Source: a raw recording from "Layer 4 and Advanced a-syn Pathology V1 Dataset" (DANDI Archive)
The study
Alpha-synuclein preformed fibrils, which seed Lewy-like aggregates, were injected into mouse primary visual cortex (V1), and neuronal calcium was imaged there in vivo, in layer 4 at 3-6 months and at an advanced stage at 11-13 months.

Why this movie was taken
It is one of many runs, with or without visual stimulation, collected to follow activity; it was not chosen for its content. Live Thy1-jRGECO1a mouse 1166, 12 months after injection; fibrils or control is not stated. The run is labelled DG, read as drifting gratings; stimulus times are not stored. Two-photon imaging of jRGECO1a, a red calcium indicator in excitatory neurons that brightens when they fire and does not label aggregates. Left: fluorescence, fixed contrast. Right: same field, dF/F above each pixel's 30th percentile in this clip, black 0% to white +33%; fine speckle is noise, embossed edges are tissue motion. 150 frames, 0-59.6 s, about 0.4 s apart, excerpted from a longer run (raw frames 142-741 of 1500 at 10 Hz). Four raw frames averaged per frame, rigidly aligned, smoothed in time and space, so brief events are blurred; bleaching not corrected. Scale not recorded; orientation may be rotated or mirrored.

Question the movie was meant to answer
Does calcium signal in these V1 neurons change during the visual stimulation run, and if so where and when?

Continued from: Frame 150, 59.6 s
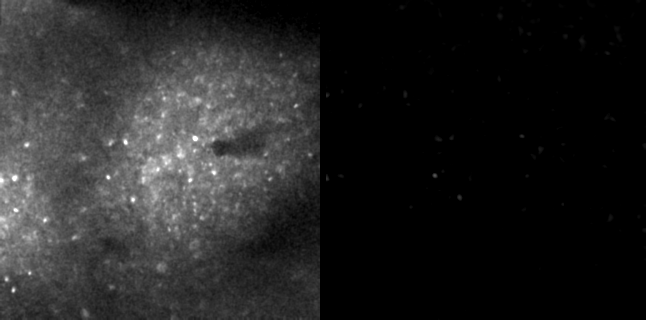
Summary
Excitatory neurons in this V1 patch fire in sparse bursts, many of which recur every 4.0 s, and jRGECO1a reports the resulting calcium entry and clearance. The surrounding neuropil pools signal from many dendrites and axons; it rises and falls on the same cycle, probably through shared synaptic input.

One outer cell stays elevated from 0 to about 5 s, then declines over some 15 s with further peaks near 7 and 10.6 s. Other cells repeat. A pair below the vessel fires early in the cycle, for example at 13.2, 40.0, 45.2, 49.2 and 57.2 s. A cell just inward of the outer pair and one below and beyond the vessel fire about 1.8 s later, near 2.6, 6.8, 10.6, 18.6, 22.8, 30.6 and 42.4 s. Shared rises are strongest at 2.4 s and during 4-5, 8-10 and 13.2 s, and lows recur near 3.2, 7.2, 12, 15.2, 19.2, 23.2, 27.2, 31.2, 35.2 and 43.6 s. The whole field dims by about a fifth over the minute and ends near or below baseline; bleaching probably contributes, so that is not proof of silence.

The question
Yes, calcium changes, and its timing points to the stimulus. Local signals at 66 sites follow a 4.0 s period, against 0-4 sites at other periods tested. The other three grating runs examined show the same period; a spontaneous run from this mouse does not. The tissue's movement does not follow it either. The cycle is therefore probably that of the gratings, although stimulus times are not stored and which part of it was grating or blank is unknown.

Most strong responders lie in the labelled tissue around the vessel, a few in the dim tissue between (42.0-42.4 s) or toward the lower edge (2.4 and 45.2 s). Some respond on nearly every cycle; others only on some, such as the cell just past the vessel at 2.4, 22.4 and 34.4 s, as tuning to one direction would produce. Without the treatment, nothing can be tied to alpha-synuclein.

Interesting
1. Many bright puncta persist from 0.0 to 59.6 s with almost unchanged contrast, even as the field dims. jRGECO1a is known to collect in lysosomes in these mice (PMC6181368); age-related lipofuscin is another possibility. Their stability is clear, but their identity is a guess. Spectral imaging, age-matched mice without indicator and LAMP1 staining would test this.

2. Two groups of cells alternate within each cycle, about 1.8 s apart, for example below the vessel at 49.2 s and inward of the outer pair at 46.8 and 50.0 s. They may prefer the grating and the blank, or the start and end of one stimulus. I am confident of the alternation, not of its meaning. The stimulus log aligned to the full 10 Hz run would settle it.

3. The field-wide falls, often 4-8% within about 1 s, reach the vessel lumen and poorly labelled tissue. Out-of-focus neuropil, which is known to reach vessel lumens (PMC5519560), or stray screen light could do this. Clear movement occurs mainly near 28-31 s, with smaller shifts later, so it cannot explain most of them. A calcium-insensitive reference label and a run with the screen on but the eyes covered would separate these.

